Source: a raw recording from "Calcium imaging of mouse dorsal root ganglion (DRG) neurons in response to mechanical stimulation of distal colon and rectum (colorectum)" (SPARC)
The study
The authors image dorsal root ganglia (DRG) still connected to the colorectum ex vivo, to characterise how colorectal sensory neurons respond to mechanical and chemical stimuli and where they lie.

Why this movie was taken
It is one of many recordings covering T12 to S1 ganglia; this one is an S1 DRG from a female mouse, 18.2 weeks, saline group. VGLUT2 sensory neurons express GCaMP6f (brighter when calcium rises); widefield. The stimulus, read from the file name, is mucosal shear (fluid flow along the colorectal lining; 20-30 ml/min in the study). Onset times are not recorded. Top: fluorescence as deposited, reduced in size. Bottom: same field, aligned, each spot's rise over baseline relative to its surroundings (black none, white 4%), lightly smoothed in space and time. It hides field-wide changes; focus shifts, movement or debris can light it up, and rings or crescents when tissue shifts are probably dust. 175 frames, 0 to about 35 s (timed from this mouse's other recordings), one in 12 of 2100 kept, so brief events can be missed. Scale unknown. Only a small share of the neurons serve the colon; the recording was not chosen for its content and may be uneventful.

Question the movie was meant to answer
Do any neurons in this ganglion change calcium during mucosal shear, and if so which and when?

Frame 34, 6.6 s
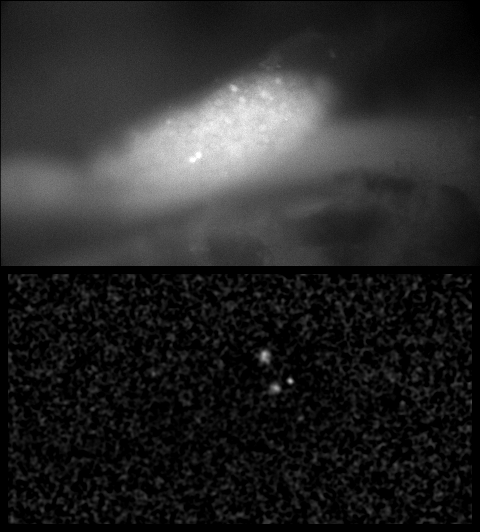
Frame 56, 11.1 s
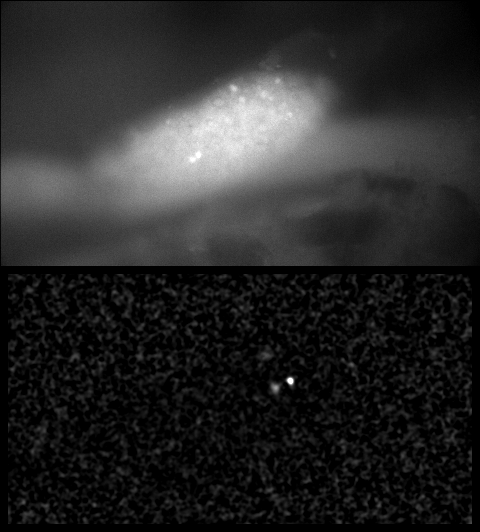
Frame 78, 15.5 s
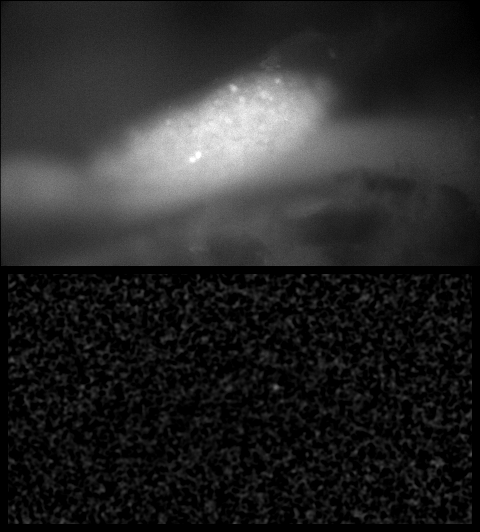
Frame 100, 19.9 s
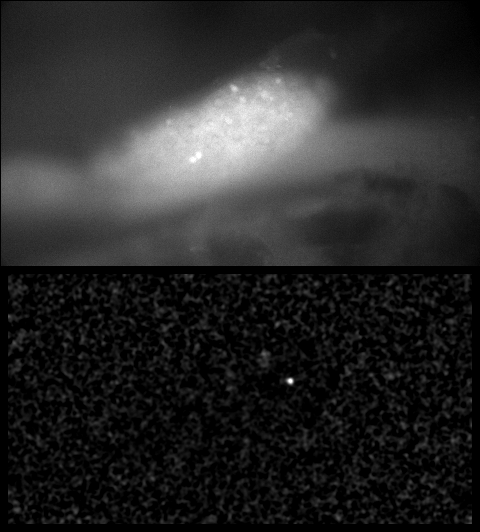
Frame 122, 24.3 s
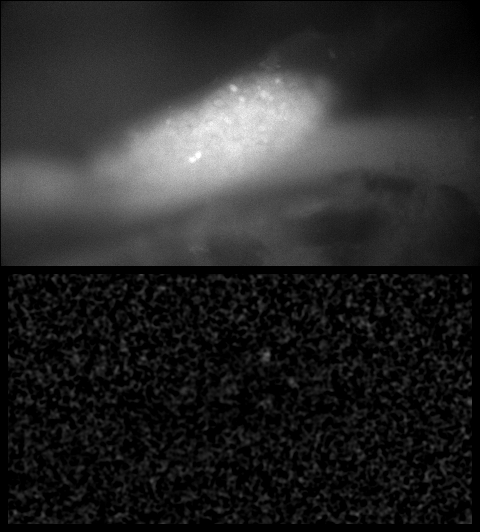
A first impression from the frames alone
One marginal soma has its clear calcium activity only between the two tissue shifts that probably mark flow. Seen: this soma is flat before the field jolts at about 4.4 s. It rises from about 5.0 s, peaks near 6.4 s, fluctuates at a lower level, and is lost by about 27.6 s, soon after the tissue starts to move back. Only a very faint rise near 31 to 32 s falls outside this window. Inference: a shear-sensitive afferent with a strong initial and weaker sustained discharge would look like this. The same timing would also fit a neuron excited by stretch of the nerve or ganglion itself, because the whole tissue is displaced for the same 22 s. Against both, the notes say a soma in the same place did not follow flow times in the mouse's other shear recording, and there is only one onset here.

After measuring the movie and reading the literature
Nerve cell's match to flow does not repeat
One sensory nerve cell brightened only during the probable fluid flow in this recording, but in the one other flow recording of the same ganglion it was active beforehand and quiet for about ten seconds while flow was probably on, so its timing here is not good evidence that it senses flow.

What the cell does. A soma near the upper margin of this S1 ganglion brightens about half a second after the tissue jolts. The trace clears its pre-stimulus noise at frame 27, 5.2 s, peaks at 3.6% at 6.4 s, sags to an irregular 1.3-2%, and is gone by about 27 s as the tissue moves back. It is 1 of 4 clearly active cells and the only one confined to this window. The signal is real: 83 inactive bright spots, measured the same way, never exceed 0.6%, against 1.3% (plateau) and 3.2% (peak) for the target, and it survives three ROI sizes. A small sharpness step and a displacement-locked dust spot mean part of the plateau may be optical. The first reader's description is accurate.

Does it follow flow or stretch? The test that matters, repeated trials against logged valve times, cannot be run. The one available repeat comes out against it. In the other shear recording the soma, matched to about half a pixel, stands at 2.46% before the first shift (0 of 84 controls as high), falls to 0.15% at 7-17 s, well within controls, and rises to 3.08% at 18-26 s. The two shear traces do not correlate (r = -0.07). A spot at this place is also above all 70 controls before any shift in one distension movie; in the other it is not clearly above controls, and identity is less secure in both.

What speaks for a stimulus link: only 1.7% of circular shifts give as large an in-window excess here, though one of four cells was picked for this and another cell scores 2.3%. Episodes in both shear movies end at 26.6-26.8 s, near probable flow end. One of two T12 shear movies shows clear displacement over a similar window.

Explanation. The simplest reading is irregular ongoing activity, one episode of which coincided with the stimulus window. That is inferred: there is no unstimulated recording, and cause and target organ are untested. An unreliable shear or stretch afferent remains possible, together about one in four.

Literature. The passages read in the source paper and its predecessor classify responders and do not discuss ongoing activity. The nearest opened report describes irregular spontaneous firing with quiet spells of up to 30 s in human rectal nerves; spontaneous calcium activity is described in mouse ganglia. The case is ordinary. Its use is a caution for this one cell: single-trial timing would call it a shear responder, and the second trial does not bear that out.

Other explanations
1. Shear-sensitive colorectal afferent with unreliable responses on top of ongoing activity: about 15%. For: timing here; episodes in both shear movies end at 26.6-26.8 s. Against: ten seconds at baseline inside the probable window in the only repeat, and 2.46% before it.

2. Neuron excited by stretch of nerve or ganglion, or by a colonic contraction that also moves tissue: about 10%. For: onset right after the jolt; in Lyr1_3 the second episode begins as the frame-to-frame jitter stops, about 17.5-18 s; in Lyr1_2 the clearest activity follows the first shift. Against: in Lyr1_3 the signal falls when displacement begins, and in 2 of 3 other movies it is above all controls before measurable movement.

3. Focus, movement or dust artefact: about 3% for the whole signal; perhaps 10-15% that it makes part of the plateau. Against: control spots stay below 0.6%. For: the sharpness step and the displacement-locked dust spot.

4. Two adjacent cells confused between movies: about 2% for the shear pair. Plausible for the distension movies, where the activity centroid misses the expected place by about 1.5-3 px.

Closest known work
Nearest: PMC5298880 (passages opened). Human rectal nerves ex vivo fire irregularly without stimulus in 24 of 28 nerves, with occasional quiet periods of up to 30 s. Same: irregular ongoing activity with quiet gaps. Differs: human, multiunit nerve; our cell's target is unknown. What is left as new: only one mouse S1 soma seen this way, with no mechanism.

PMC6513768 (passages opened): same preparation, stimuli and ganglion levels; classifies responders. No passage returned on ongoing activity.

PMC7991386 (passages opened): source method paper.

PMC11017743 (passages opened): spontaneous calcium activity in mouse L4 DRG in vivo; 7.9% of neurons flagged active in saline controls. Differs: GCaMP6s, hind-limb ganglion, in vivo.

PMC3791392 (passages opened): ongoing calcium discharge in spinal afferent endings of stretched mouse colon. Relevant to rival 2. Differs: endings, held stretch.

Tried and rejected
Registration gave frame-to-frame jumps of about 0.4-0.5 px between two positions, probably fixed dust competing with tissue. Repeated with Gauss-Newton, phase correlation on several regions, and a median over 24 tiles; the jumps persisted, but the target trace was similar under both corrections used for traces and the main shifts agreed. The first phase-correlation call failed on a keyword and was rerun.

Considered whether Lyr1_3 and Lyr2_3 were one trial seen by two cameras, since the paper images two planes at once. Rejected: target and bright-pair cell traces differ entirely.

T12 shear movies, timing only: one (20200129) shows clear displacement from about 5.5 to 27.7 s; the other (20200206) only a slight step at about 5.5 s and no clear return. So 1 of 2 supports a flow window of about 5-27 s.

Corrected on review: I first counted pre-shift activity in 3 of 3 other movies. Against controls it holds in 2 of 3; the Lyr1_2 distension value is within control scatter. A few controls in the distension movies had extreme values (max 12-22%).

